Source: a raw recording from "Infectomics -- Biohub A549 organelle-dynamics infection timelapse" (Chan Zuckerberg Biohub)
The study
Live A549 human lung adenocarcinoma cells carrying fluorescent reporters were filmed on Mantis, a combined label-free and light-sheet microscope, in three conditions: uninfected (well B2), dengue virus at MOI 5 (B3) and Zika virus at MOI 5 (B4), 81 fields each.

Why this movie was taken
It is one of the Zika fields in a collection made to record cell and organelle dynamics during infection; it was not chosen for what it shows and may be uneventful. Left: fluorescence, green = CAAX-mScarlet (plasma membrane), magenta = H2B-IFP (nucleus). Right: label-free phase of the same field, one plane. No channel reports which cells are infected. There are 11 frames, 120 min apart, from 5 to 25 h after infection (taking the archive's 'hours post perturbation' as the first frame); virus addition is not filmed. Scale 0.260 µm per pixel. Fluorescence is a projection that may not span the cells' whole depth, shown at gamma 0.7 with fixed contrast; the brightest parts can saturate. Bleaching, drift and focus are uncorrected. Fields of one well can overlap, so they are not independent replicates.

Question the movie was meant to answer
Do the shape, membrane, nuclei, number or arrangement of cells in a Zika-exposed well change between 5 and 25 h, and if so how and when?

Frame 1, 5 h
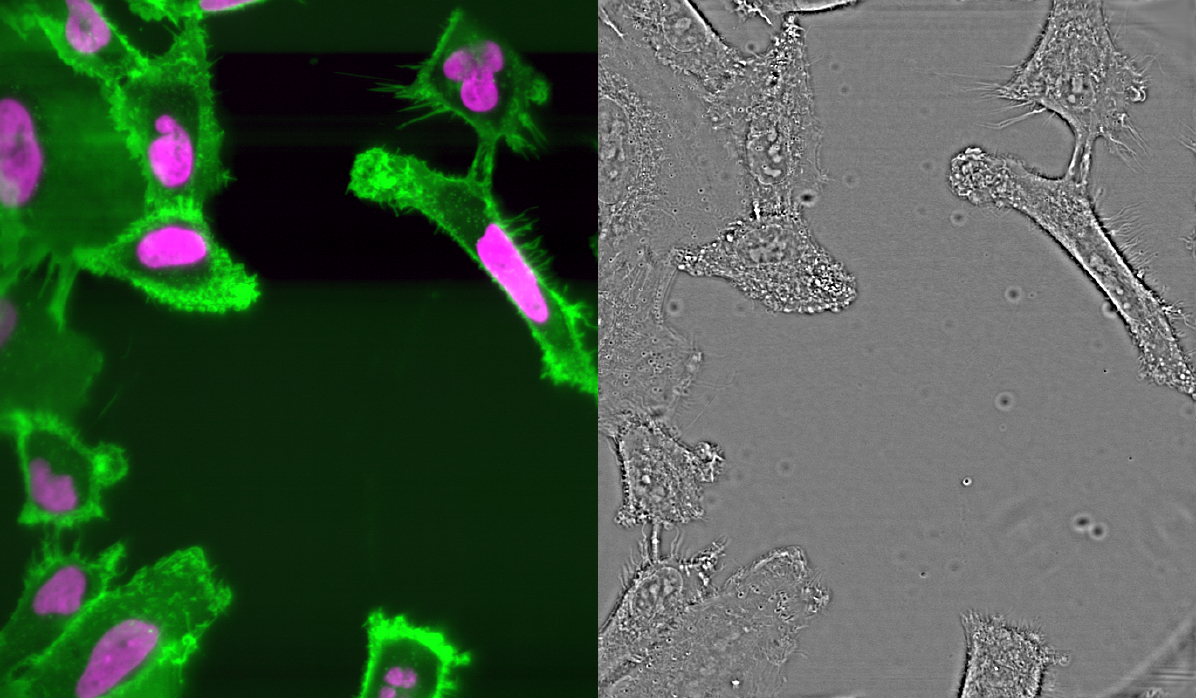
These are A549 lung carcinoma cells, adherent and motile, whose actin cortex shapes a plasma membrane marked by lipid-anchored CAAX-mScarlet, while H2B-IFP marks chromatin. In other work, Zika virus enters by endocytosis and copies its RNA on remodelled ER membranes, with new virus usually appearing from about half a day onward. At 5 h any infected cell is therefore probably still early in replication, and the movie asks whether shape, nuclei or cell number change as that programme advances. Nothing here shows which cells are infected.

For now the cells look alive, attached and in interphase: their chromatin is uncondensed, none is rounded up, and phase shows granular, intact cytoplasm. They are sparse, with much open substrate to migrate into. The elongated cell carries dense membrane folds at one end, probably ruffles, fine protrusions along its flank, and CAAX puncta that are probably endosomes. A membrane bridge joins it to the cell above, either an adhesive contact or a remnant of division. Very spread, dimmer cells lie beside compact, bright ones, so reporter level and thickness already vary.

The upper cell's nucleus is three-lobed or multiple, and other nuclei are budded or split. Mitotic errors in this aneuploid line could explain that, so it is baseline, not evidence of infection.

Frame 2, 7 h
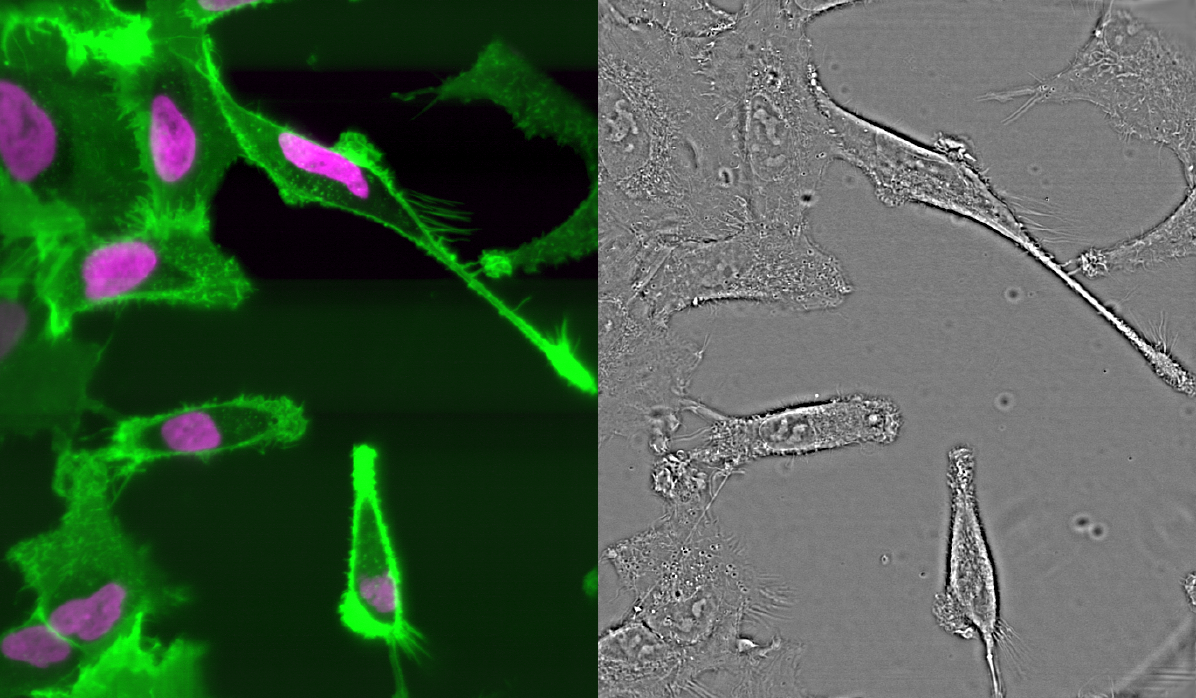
Migration dominates this interval. The elongated cell has advanced about two nuclear lengths toward its folded end and now touches the left-hand group, which supports reading those folds as leading-edge ruffles. Its rear has not kept up: a long tail still reaches back to where the cell lay, probably because rear adhesions release more slowly than actin polymerisation advances the front. The earlier bridge is gone, so it was not a stable link; a neighbour's ruffled tip now meets the tail through fine strands.

Two other cells, probably those at the left and bottom earlier, have become polarised spindles extending into open substrate. The left-hand group has flattened, with weaker phase contrast and thinner-looking membrane signal. Its budded nucleus, if the same one, is now a smoother oval, so that bud may have been reversible deformation rather than a mitotic error.

The three-lobed nucleus is no longer visible, but that cell may have left the field. No cell is rounded or fragmenting. Motility like this is usual for sparse A549 cells and is not evidence of infection.

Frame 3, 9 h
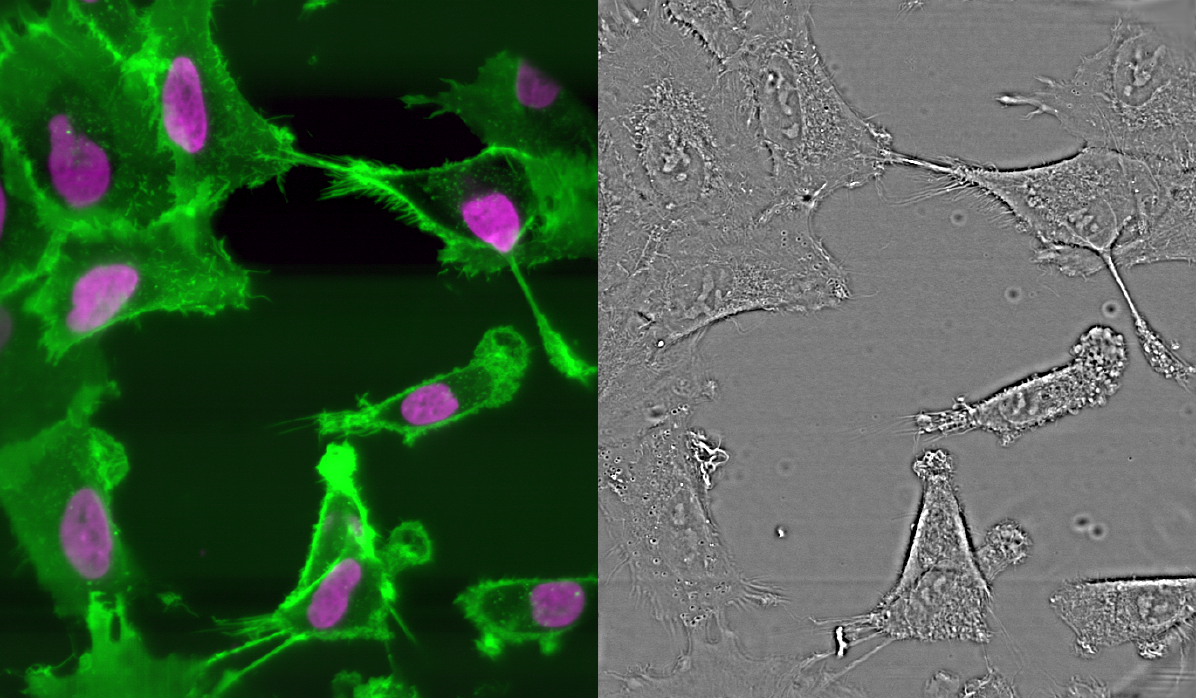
Migration still dominates, and the elongated cell has probably reversed. Its nucleus lies about 46 µm back along the former tail, whose swollen end has barely moved. Attachments to the left-hand group are now reduced to taut strands with fringing filaments, probably retraction fibres, while the cell body spreads against its right-hand neighbour. The 7 h reading of that tail as a rear simply waiting to release was therefore too firm: it was an anchor the cell could return along. The nucleus has broadened but tapers to a point at the tail's root, suggesting cytoskeletal tension.

The left spindle cell has travelled about 60 µm, led by a ruffled front and trailing retraction fibres. The lower spindle has advanced and overlaps a second cell with brighter H2B, more likely an immigrant than a sister; another cell has entered at lower right. Arrivals, not visible mitosis, best explain the added nuclei.

An upper-left nucleus carries a bud, again probably deformation. No cell is rounded or fragmenting, and nothing is specifically viral.

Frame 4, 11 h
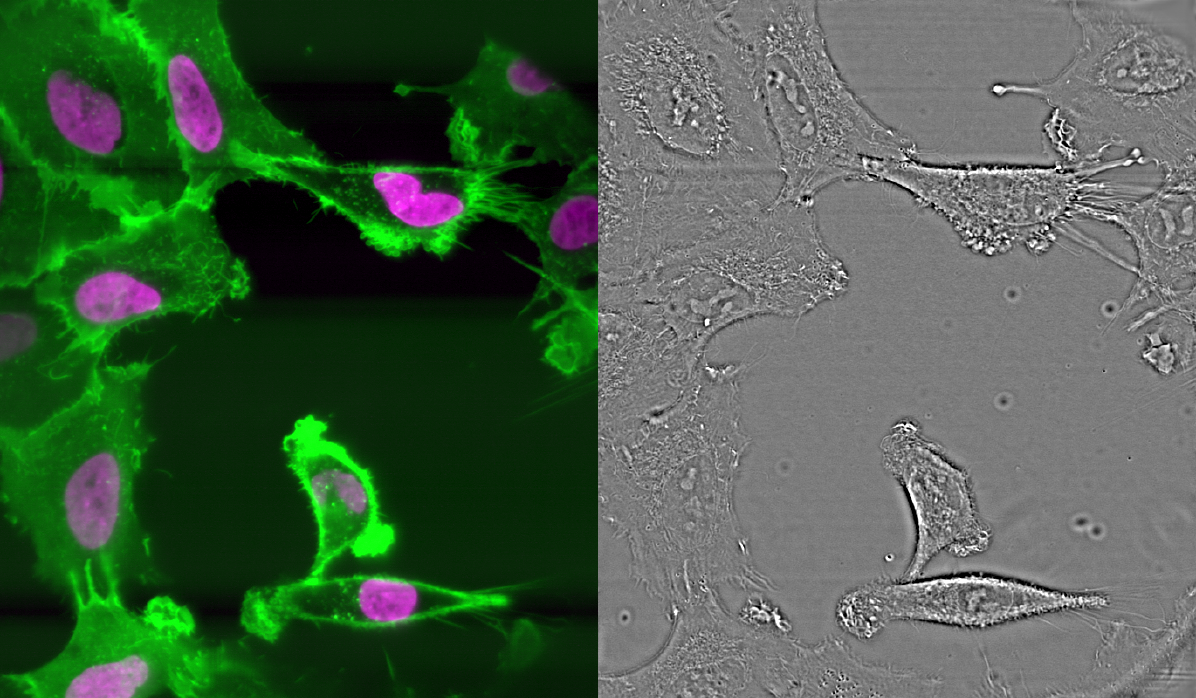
The elongated cell, if it is the same one, has shifted its grip again. Its nucleus sits about 20 µm nearer the left-hand group, the swollen tail is gone, and a fan of taut filaments, probably retraction fibres, spans the gap to its right-hand neighbour. New ruffles or blebs line its free lower edge, so protrusion is not confined to either end. At 9 h I called the tail an anchor; it has since released or been withdrawn. The nucleus is now sharply bent or bilobed, probably by opposing pulls, though an intrinsic lobe is possible.

The dim-H2B cell has separated from its overlap, confirming a distinct cell. Below it lies a spindle with a ruffled left end and a tapered right end. This may be the overlap partner, whose nucleus lay only about 14 µm away, or the lower-right arrival after a 44 µm crawl; a two-hour gap cannot separate them. The former mid-field spindle is not identifiable.

The upper-left nucleus has lost its bud, supporting reversible deformation. No mitosis or death is visible, and around the expected onset of virus release these shape changes still look like motility.

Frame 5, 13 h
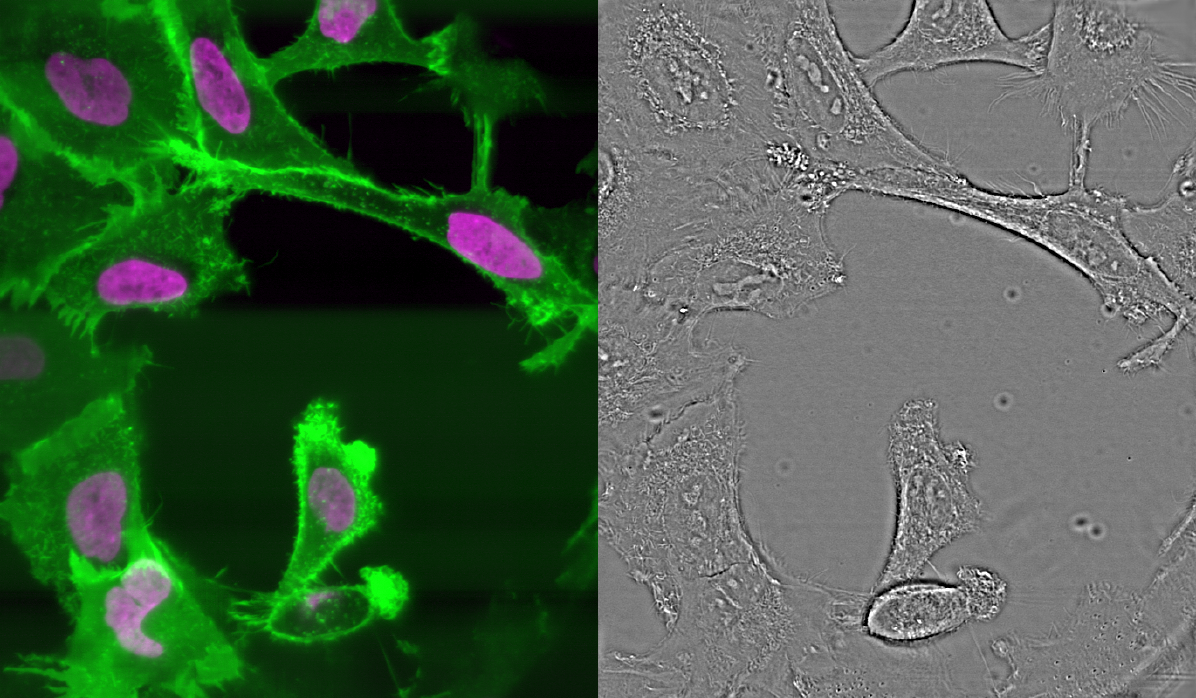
Traction along a single axis now dominates the elongated cell. It has moved about one nuclear length toward its right-hand neighbour while staying tethered to the left-hand group by a long, thin process, and its blebbed or ruffled lower flank has become a smooth, taut edge. A new strand links it to the cell above. Its nucleus is now a smooth oval, so the 11 h bend was deformation rather than an intrinsic lobe.

The lower spindle, if this is the same cell, has contracted into a compact, thick body. Its ruffles or blebs are now at the right end with fibres trailing left, suggesting reversed polarity. Its H2B has shrunk to a faint patch, perhaps because the nucleus lies outside the projected depth. Mitotic rounding, early death or a different cell remain possible, but I see no mitotic figure or fragmentation. The next frame should help.

A lower-left cell has pushed up against its neighbour, its nucleus now C-shaped, and another cell has entered at the top. One contracted cell is not evidence of infection.

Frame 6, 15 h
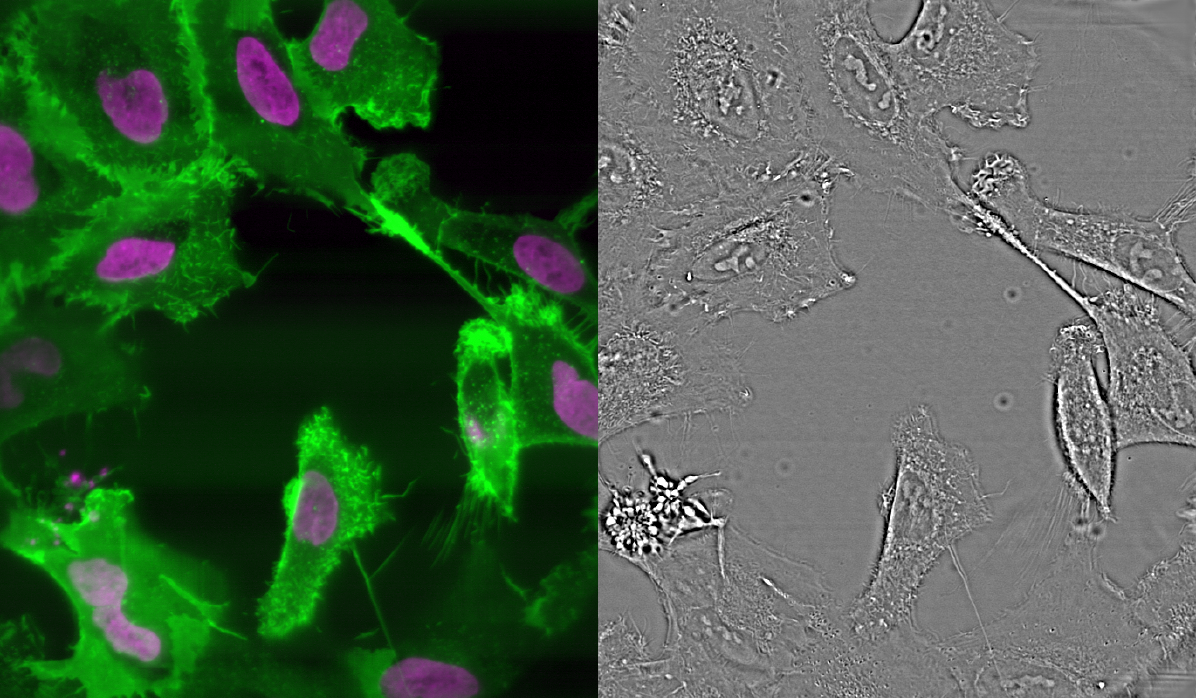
The first cell death has occurred, at lower left. One of the two crowded cells there is gone: the upper one, whose nucleus was large, smooth and intact at 13 h. In its place lie dense, blebbed clusters in phase and small H2B puncta with little CAAX, the pattern of nuclear fragmentation and apoptotic bodies. Its C-shaped neighbour persists with a stretched, constricted nucleus. Zika can kill A549 cells in other work, but one death, with no infection reporter, could also be background.

The contracted cell was not dying or dividing at 13 h: the same compact body with its faint H2B patch has probably travelled about 60 µm, ruffles leading and retraction fibres trailing, supporting the reversed polarity. Its weak H2B remains unexplained.

The elongated cell has probably moved on about 45 µm toward the lower right, its tether to the upper group thinned to a taut cord and its nucleus notched again. A neighbour has extended a ruffled lobe beside that cord.

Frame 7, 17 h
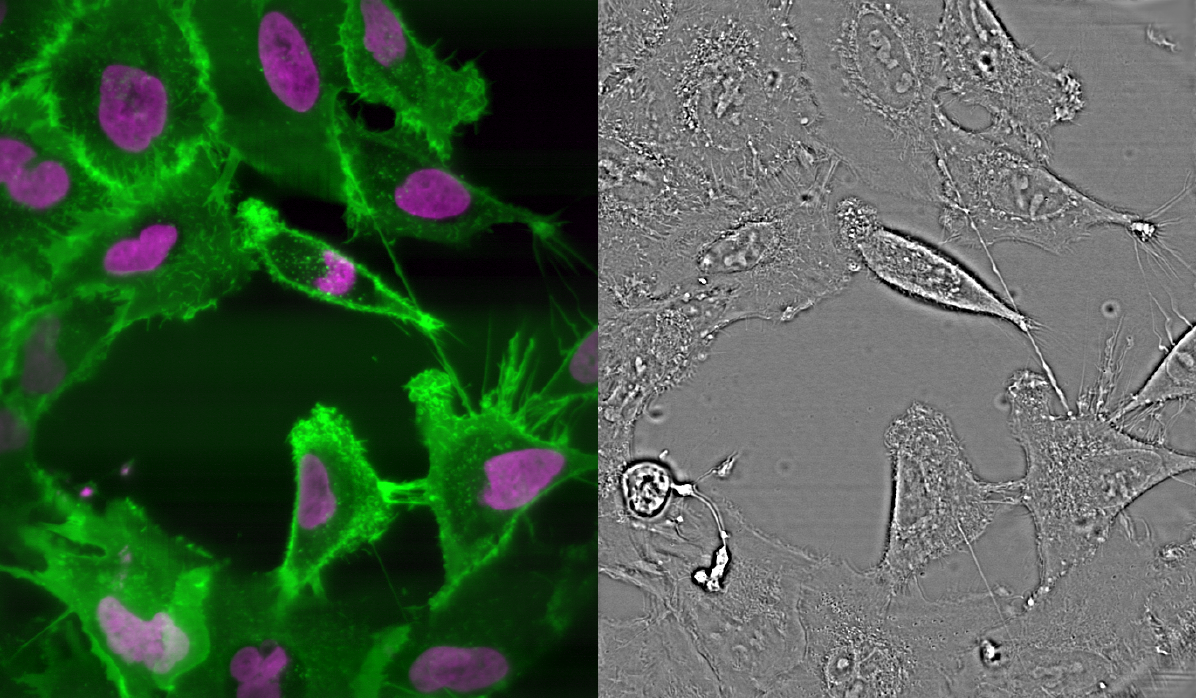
Migration still dominates, and the compact cell's missing chromatin is partly explained. If it is the same cell, it has travelled about 55 µm toward the left-hand group, with ruffles leading and a tapered rear trailing retraction fibres. Its H2B now forms a clear, C-shaped nucleus, so much of the earlier faintness was probably depth or focus. The nucleus still projects only about 110 µm², against about 180 µm² at 11 h, and its summed H2B is roughly half; limited depth in a thick cell, or a mistaken identity, could account for the rest. CAAX puncta, probably endosomes or Golgi-derived vesicles, cluster at the indentation. Zika's perinuclear replication compartment can dent nuclei in other work, but an ordinary centrosomal organelle cluster or migratory strain could do the same.

The elongated cell has moved about 25 µm down and left, its cord drawn finer but unbroken. It has raised a ruffled lobe and finger-like processes, and formed a short membrane bridge with the spindle neighbour. The cell above has moved about 35 µm left, trailing a fibre-fringed tail.

At lower left, a rounded, vesiculated body and a beaded strand now replace the debris clusters, with few H2B puncta left, which supports death. Just above, two dim nuclei lie close together at the field edge. I see no second death or mitosis. A lobed nucleus newly visible at the bottom is not infection-specific.

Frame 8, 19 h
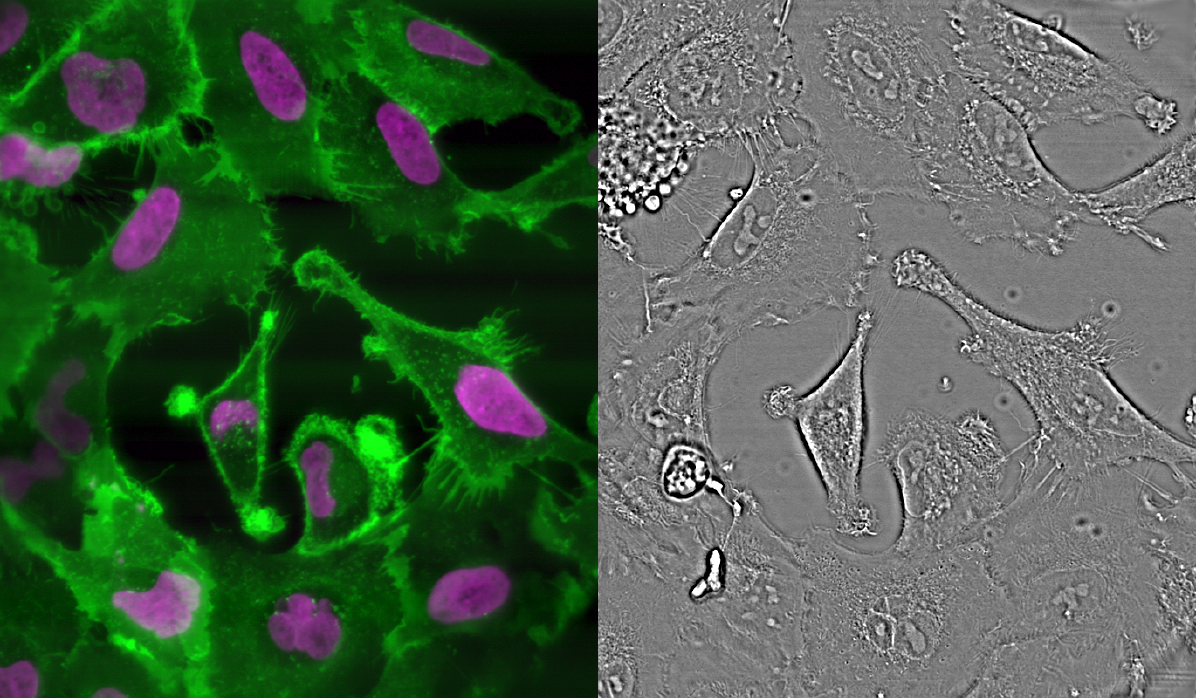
A second cell is dying or close to it, at the upper left. In phase, a cell that was flat and attached at 17 h has contracted into a grape-like mass of blebs or vesicles, leaving taut retraction fibres across the gap it vacated. An overlapping field shows the whole mass, and it is one shrinking cell, not debris lying on a healthy one. Its H2B nucleus is lobed and crumpled but not yet fragmented, so it fits early apoptosis or a vacuolating death before nuclear breakdown. Two deaths after 13 h could be Zika-related, but could still be background.

The compact cell has probably moved about 45 µm and become three-pronged, with ruffled tips and retraction fibres trailing from the upper one. Its nuclear notch has turned with the CAAX puncta, which again lie between the nucleus and a ruffled tip. That favours a polarised, centrosome-based organelle cluster, without excluding a viral compartment.

The elongated cell's long cord has snapped or retracted, its bridge to the spindle neighbour has thinned to a strand at most, and it now extends a process about 50 µm long. The spindle has rounded up partly and its nucleus has become waisted, but its H2B shows no mitotic figure. Lower cells have advanced into the open gap.

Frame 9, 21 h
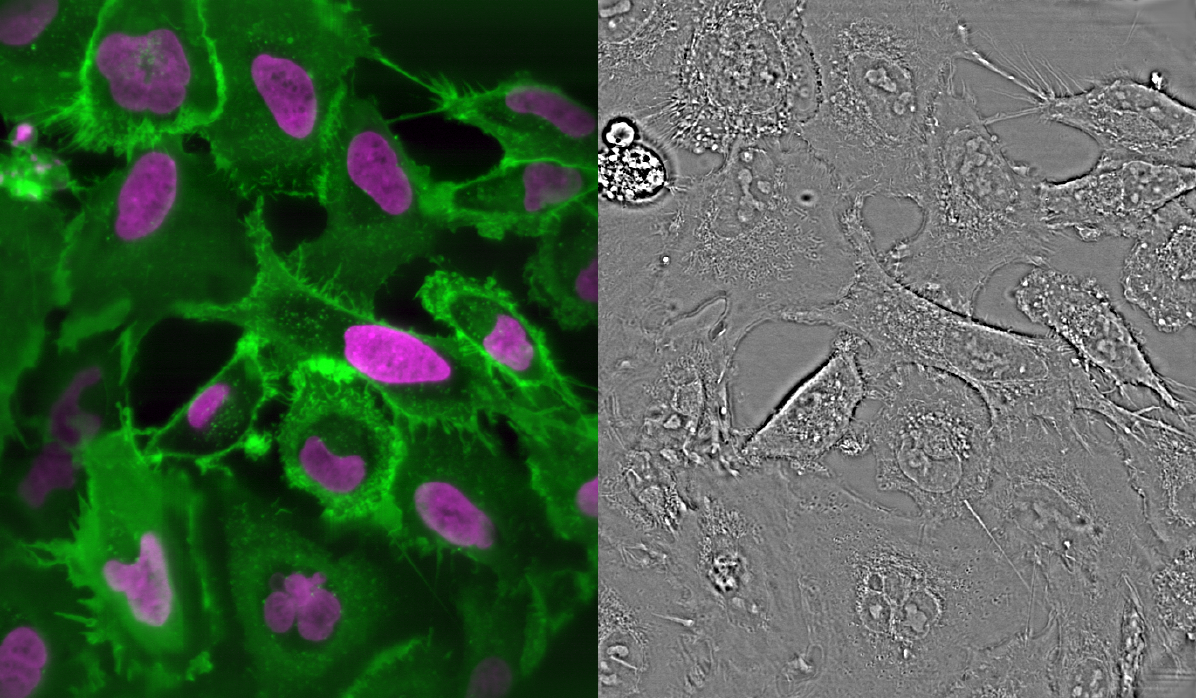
The second death is now clear. At the upper left, the grape-like mass has shrunk to a dense, vesiculated remnant, its lobed nucleus replaced by small H2B fragments beside bright, disorganised CAAX. This fits apoptosis with nuclear breakdown, although two deaths still do not establish a viral cause.

Elsewhere, cells have closed most of the gap. The elongated cell, if correctly tracked, has moved about 30 µm up and left, its long process having probably widened into a lamella that meets the upper group. The three-pronged cell has broadened against it, and its nucleus is now a smooth oval, so the notch was reversible. Its CAAX puncta remain on the side facing a ruffled tip, supporting a polarity-linked organelle cluster.

The partly rounded spindle has re-spread rather than divided, but its nucleus stays indented. Phase granules fill the indentation, either ordinary organelles or possibly a viral compartment. The bottom nucleus keeps its separate, uncondensed lobes, each with its own outline in phase, more like a multilobed or multinucleated cell than a nucleus being squeezed. Cells arriving at right explain added nuclei; no mitosis is visible.

